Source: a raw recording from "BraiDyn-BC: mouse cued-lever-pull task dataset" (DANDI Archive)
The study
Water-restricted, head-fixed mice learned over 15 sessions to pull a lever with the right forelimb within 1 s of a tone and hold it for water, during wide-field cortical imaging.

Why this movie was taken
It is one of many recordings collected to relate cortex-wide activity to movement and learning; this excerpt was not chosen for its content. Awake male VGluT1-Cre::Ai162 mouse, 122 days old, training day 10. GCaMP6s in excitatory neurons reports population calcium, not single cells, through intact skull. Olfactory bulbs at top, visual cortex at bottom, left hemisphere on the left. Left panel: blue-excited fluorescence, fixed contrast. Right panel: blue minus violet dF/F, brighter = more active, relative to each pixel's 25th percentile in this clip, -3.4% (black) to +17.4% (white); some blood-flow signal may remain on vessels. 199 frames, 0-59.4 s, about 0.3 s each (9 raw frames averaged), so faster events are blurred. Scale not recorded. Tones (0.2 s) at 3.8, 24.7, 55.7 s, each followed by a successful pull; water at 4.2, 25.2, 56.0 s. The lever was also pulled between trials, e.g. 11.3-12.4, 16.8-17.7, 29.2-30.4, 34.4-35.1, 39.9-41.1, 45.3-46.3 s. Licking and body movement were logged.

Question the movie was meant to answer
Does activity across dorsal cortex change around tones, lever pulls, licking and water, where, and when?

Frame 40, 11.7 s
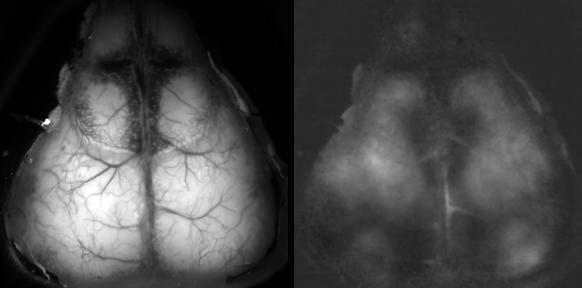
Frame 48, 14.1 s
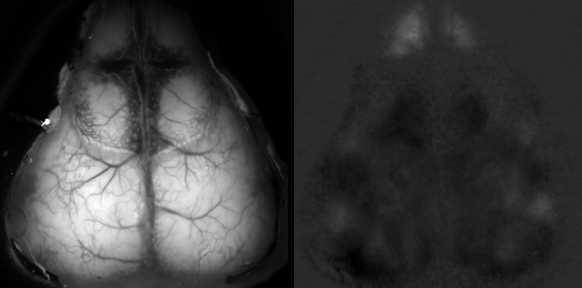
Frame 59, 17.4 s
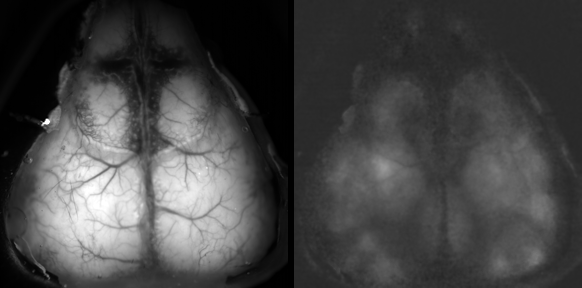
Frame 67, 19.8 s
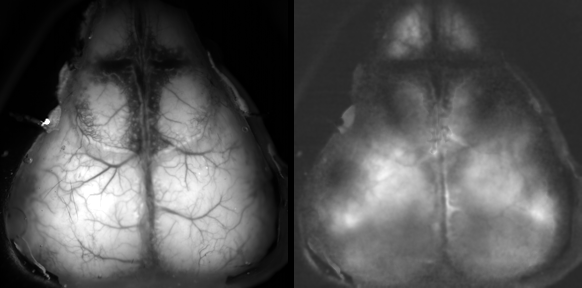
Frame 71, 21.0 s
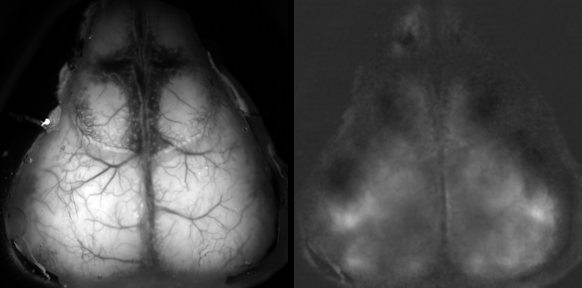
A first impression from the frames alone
Bulbs and visual cortex trade places during bodily quiet. The bulbs are dim or below reference while visual foci are present at 9.9, 15.0, 23.7, 33.9, 44.1-45.6 and 54.3 s. They are bright while visual cortex is low at 8.4, 13.5-14.1, 18.6, 31.5 and 59.4 s. Clear exceptions fall mostly around movement (19.8, 27.0-28.5, 40.5, 48.0 s), when both can be active. The notes treat the bulbs as merely independent or pair them with posterolateral bands. An alternation at rest, overridden by movement, could reflect switching between sniffing or whisking and a visual or offline state (inference). Other work shows that respiration and arousal shape cortical state. Frames were compared by eye, so selection bias is possible.

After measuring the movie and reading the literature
Weak smell-bulb versus visual opposition in one mouse
In one mouse, small visual-cortex spots tended weakly to be bright when the olfactory bulbs were dim during low body movement, but three other mice did not show this, and the steadier pattern was that the bulbs stayed active after lever pulls in all six recordings.

What the claim needs and lacks comes first. It needs full-session data at full rate, breathing, whisker and eye signals, and the violet channel alone. None was available, so the proposed switch between sniffing and a visual or offline state is untested.

What is seen is a weak, local opposition in one mouse. At low load the bulb and the small visual foci correlate at -0.26 in the main clip (P 0.006) and -0.32 on day 2 (P 0.047), but not on day 3 (-0.11). Three other mice give no negative relation, and one is clearly positive. The result depends on the ROI: the broad visual area gives -0.15 (P 0.17) and the quietest frames -0.05. I first missed the small-focus result because my ROI diluted the foci. Tests were not corrected for multiplicity. Regressing out lever and load strengthens the main-clip relation (-0.34 to -0.47), which speaks against my earlier reading that timing around pulls made the exchange. That reading also fails because visual activity in the main clip is not higher before pulls than after.

The word alternation is too strong. In low-load frames of the main clip the two were opposed in 53 of 101 against a null of 46 (P 0.086), and both were low in 39. Four of six bulb-bright examples had load at or above average, so they were not quiet.

The firmer regularity is that the bulb is higher in the 2 s after pulls than before in 6 of 6 clips, and lever and load predict it in held-out blocks in 5 of 6, whereas they predict the visual area poorly. Movement-linked bulb activity with largely independent visual transients would leave visual foci alone when the bulb is at its floor. Sniffing is a plausible driver, since sniff bursts raise bulb calcium in clean air (PMC3610170), but this is inference.

Could processing have made it? Raw blue fluorescence carries the same traces, so violet subtraction did not create the signals, though residual blood flow remains possible. The 25th-percentile reference only shifts each pixel and cannot alter correlations. Averaging nine frames blurs faster events and could hide sniff-rate dynamics. A one-minute excerpt with about ten pulls is short, and it could produce a chance relation; day 2 is a partial repeat, day 3 is not.

The source paper reports that bulb and visual cortex share pupil-like time courses around pulls, which is compatible with joint activation during movement and leaves the quiet case open. I found no printed report of the opposition. I put the genuine within-mouse effect at roughly one in four to one in five.

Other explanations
1) Genuine quiet-state opposition in this mouse. For: small-focus r -0.26 and -0.32 in 2 of 3 of its clips, behaviour-regressed -0.45 and -0.26. Against: third clip null, strict quiet null, 0 of 3 other mice, several ROIs and tests without correction. About 25%.
2) Shared-signal removal: the global-partial value (-0.53) is partly a by-product, and medial frontal and retrosplenial cortex are as negative as visual in several maps. It cannot explain the unpartialled -0.26.
3) Blood flow or violet subtraction: raw blue keeps the traces, but raw blue low-load r is only -0.08 (main), -0.13 (day 2), -0.19 (day 3) with the broad ROI, and violet alone is unavailable. About 5%.
4) Eye movement or light drives visual transients rather than an offline state: untested, compatible with both explanations.
5) Frame picking: contributes (many non-quiet frames among the examples), but the small-focus value shows it is not everything.

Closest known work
Nearest opened: PMC12307678, same dataset; bulb and VISp both follow pupil around pulls (same: bulb tied to movement/arousal; differs: no low-movement comparison). What is left as new: a weak low-movement opposition in one mouse, unproven.
PMC11209646 (opened, passages): arousal correlates positively with limb somatosensory areas and back to V1; bulb not mentioned in passages read.
PMC3610170 (opened, passages): sniff bursts raise bulb output-neuron calcium even in clean air; no cortex imaged.
PMC7378796 and PMC9671502: not opened, abstracts only.
Searches returned no bulb versus visual alternation.

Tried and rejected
Broad-ROI plain, low-load, strict-quiet and away-from-pull correlations: none significantly negative in any clip. Lag search: no common negative lag (-0.9, -1.2, +3.0 s and others). Global-partial: negative beyond chance in 4 of 6 over all frames, not visual-specific, biased. First peak test used an unfair null, replaced in a check. Pull-phase explanation of the exchange: rejected for the main clip. Bulb-somatosensory pairing: r 0.56-0.85 over all frames in 6 of 6, but the ROI was chosen after seeing the map, at low load it is not significant in other6 (0.28) and other2 (0.25), and after regression it vanishes in other2 (0.07), so it is a lead only. Bulb lag of 0.3-0.9 s behind the cortical mean in 6 of 6 may be slower decay and is one to three frames.

